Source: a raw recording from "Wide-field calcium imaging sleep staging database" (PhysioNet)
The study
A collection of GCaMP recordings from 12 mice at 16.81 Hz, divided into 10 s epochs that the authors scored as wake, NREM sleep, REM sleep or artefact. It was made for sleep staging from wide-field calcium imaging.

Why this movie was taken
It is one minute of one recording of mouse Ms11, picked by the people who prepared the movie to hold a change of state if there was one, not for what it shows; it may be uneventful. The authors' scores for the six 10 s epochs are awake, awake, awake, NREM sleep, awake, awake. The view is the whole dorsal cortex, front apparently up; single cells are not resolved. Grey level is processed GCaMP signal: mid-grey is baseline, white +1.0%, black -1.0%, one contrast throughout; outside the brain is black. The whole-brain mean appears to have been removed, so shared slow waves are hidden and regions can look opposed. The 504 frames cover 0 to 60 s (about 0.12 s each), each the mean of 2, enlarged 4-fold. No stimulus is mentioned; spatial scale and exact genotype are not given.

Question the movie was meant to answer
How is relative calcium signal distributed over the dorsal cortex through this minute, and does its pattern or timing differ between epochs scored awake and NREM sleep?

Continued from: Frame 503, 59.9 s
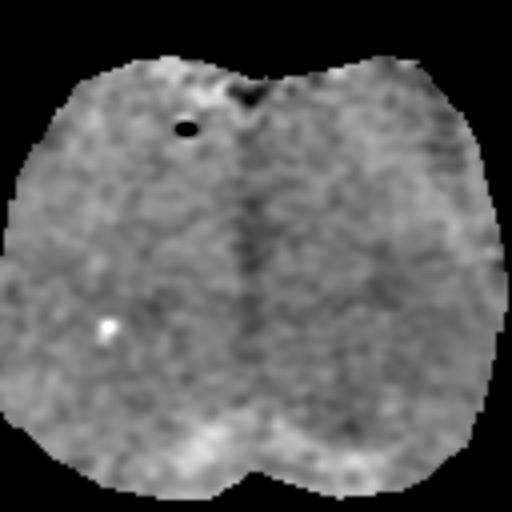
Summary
Cortical neurons take up calcium when they fire, so GCaMP here reports pooled regional activity relative to the brain-wide mean. Callosal and thalamic inputs commonly coordinate matching areas of the two hemispheres. During scored wake, activity shifted gently: frontal-motor cortex was often low in the first 8 s, and one lateral parietal-temporal area was high at about 8 to 11.5 s. At 13.8 s medial somatosensory-parietal cortex rose in both hemispheres as the mouse probably moved, then the rise spread sideways and back while the front fell. Rapid posterior border reversals at 0.1, 10, 11.5, 13.8, 21 and 24.6 s were probably movements.

In the scored NREM epoch (30 to 40 s), somatosensory-parietal cortex became modestly high and the midline fell about 0.45% within two seconds. A movement-like burst at 33.6 to 33.9 s then faded, leaving a mostly quiet interior. Stronger movement-like changes crossed into wake at 40.0 to 42 s and left a lasting posterior gain of about 0.3%. Afterwards visual-parietal cortex dipped at 42 to 43.8 s, medial somatosensory cortex was low to about 48.7 s, and lopsided parietal-somatosensory lows came at 52.0 to 53.5 s and from 56 s.

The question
The movie answers this partly. Relative signal is mostly weak (0.1 to 0.3%) and often bilateral in the interior, but strong at the borders, where changes are often too fast for GCaMP. It does not establish a wake-NREM difference. Residual interior fluctuation at 0.3 to 1.1 Hz in the NREM epoch lies within the range of the five wake epochs. Bilateral visual-parietal dips came in wake (22.8 to 24, 29, 42 to 43.8 s) and NREM (34.2 to 34.8 s), and fast border reversals in both. The clearest change at NREM onset is the midline fall, but it continued into wake after a brief reversal at 40 s. In another minute of this mouse scored entirely awake, a similar lasting midline loss followed a movement, and in another minute with NREM the midline was raised, so it is not a reliable sign of sleep. There is only one NREM epoch, and mean removal hides shared slow waves.

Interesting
1. Parietal-somatosensory lows recur, broader in one hemisphere (52.0 to 53.5 s, 56 s onward). They could reflect slow, unequal regulation of firing through callosal or thalamic input. Confidence is low, because that hemisphere's lateral cortex fluctuates two to three times more strongly than its partner here and in two other recordings of this mouse, whatever the scored state, so expression or window clarity may differ. Recording haemoglobin-corrected signal with electrodes in both hemispheres, then silencing callosal input, would test this.

2. The midline steps down at NREM onset and stays low, sometimes with side arms (31.7, 41.5, 50.5 s). Blood volume, which rises in the sleep of other mice [PMC7758068], or small displacement beneath the sutures is likelier than quieter cingulate-retrosplenial neurons; my confidence is moderate. Reflectance imaging and a calcium-insensitive fluorophore would separate them.

3. A movement-like event interrupts scored NREM. One anterolateral edge brightens from 32.9 s and the other by 33.5 s, before the posterior border swings at 33.6 to 33.9 s, and both edges stay bright to about 36 s. It may be a twitch or brief arousal with orofacial sensorimotor activity. Movement is supported by another minute of this mouse, in which such border swings were absent through 30 s of scored REM sleep and returned in wake. I am fairly confident of displacement but unsure about arousal or firing. Simultaneous EEG, muscle recording and face video could distinguish them, with motion-corrected imaging testing whether the edge signal survives.

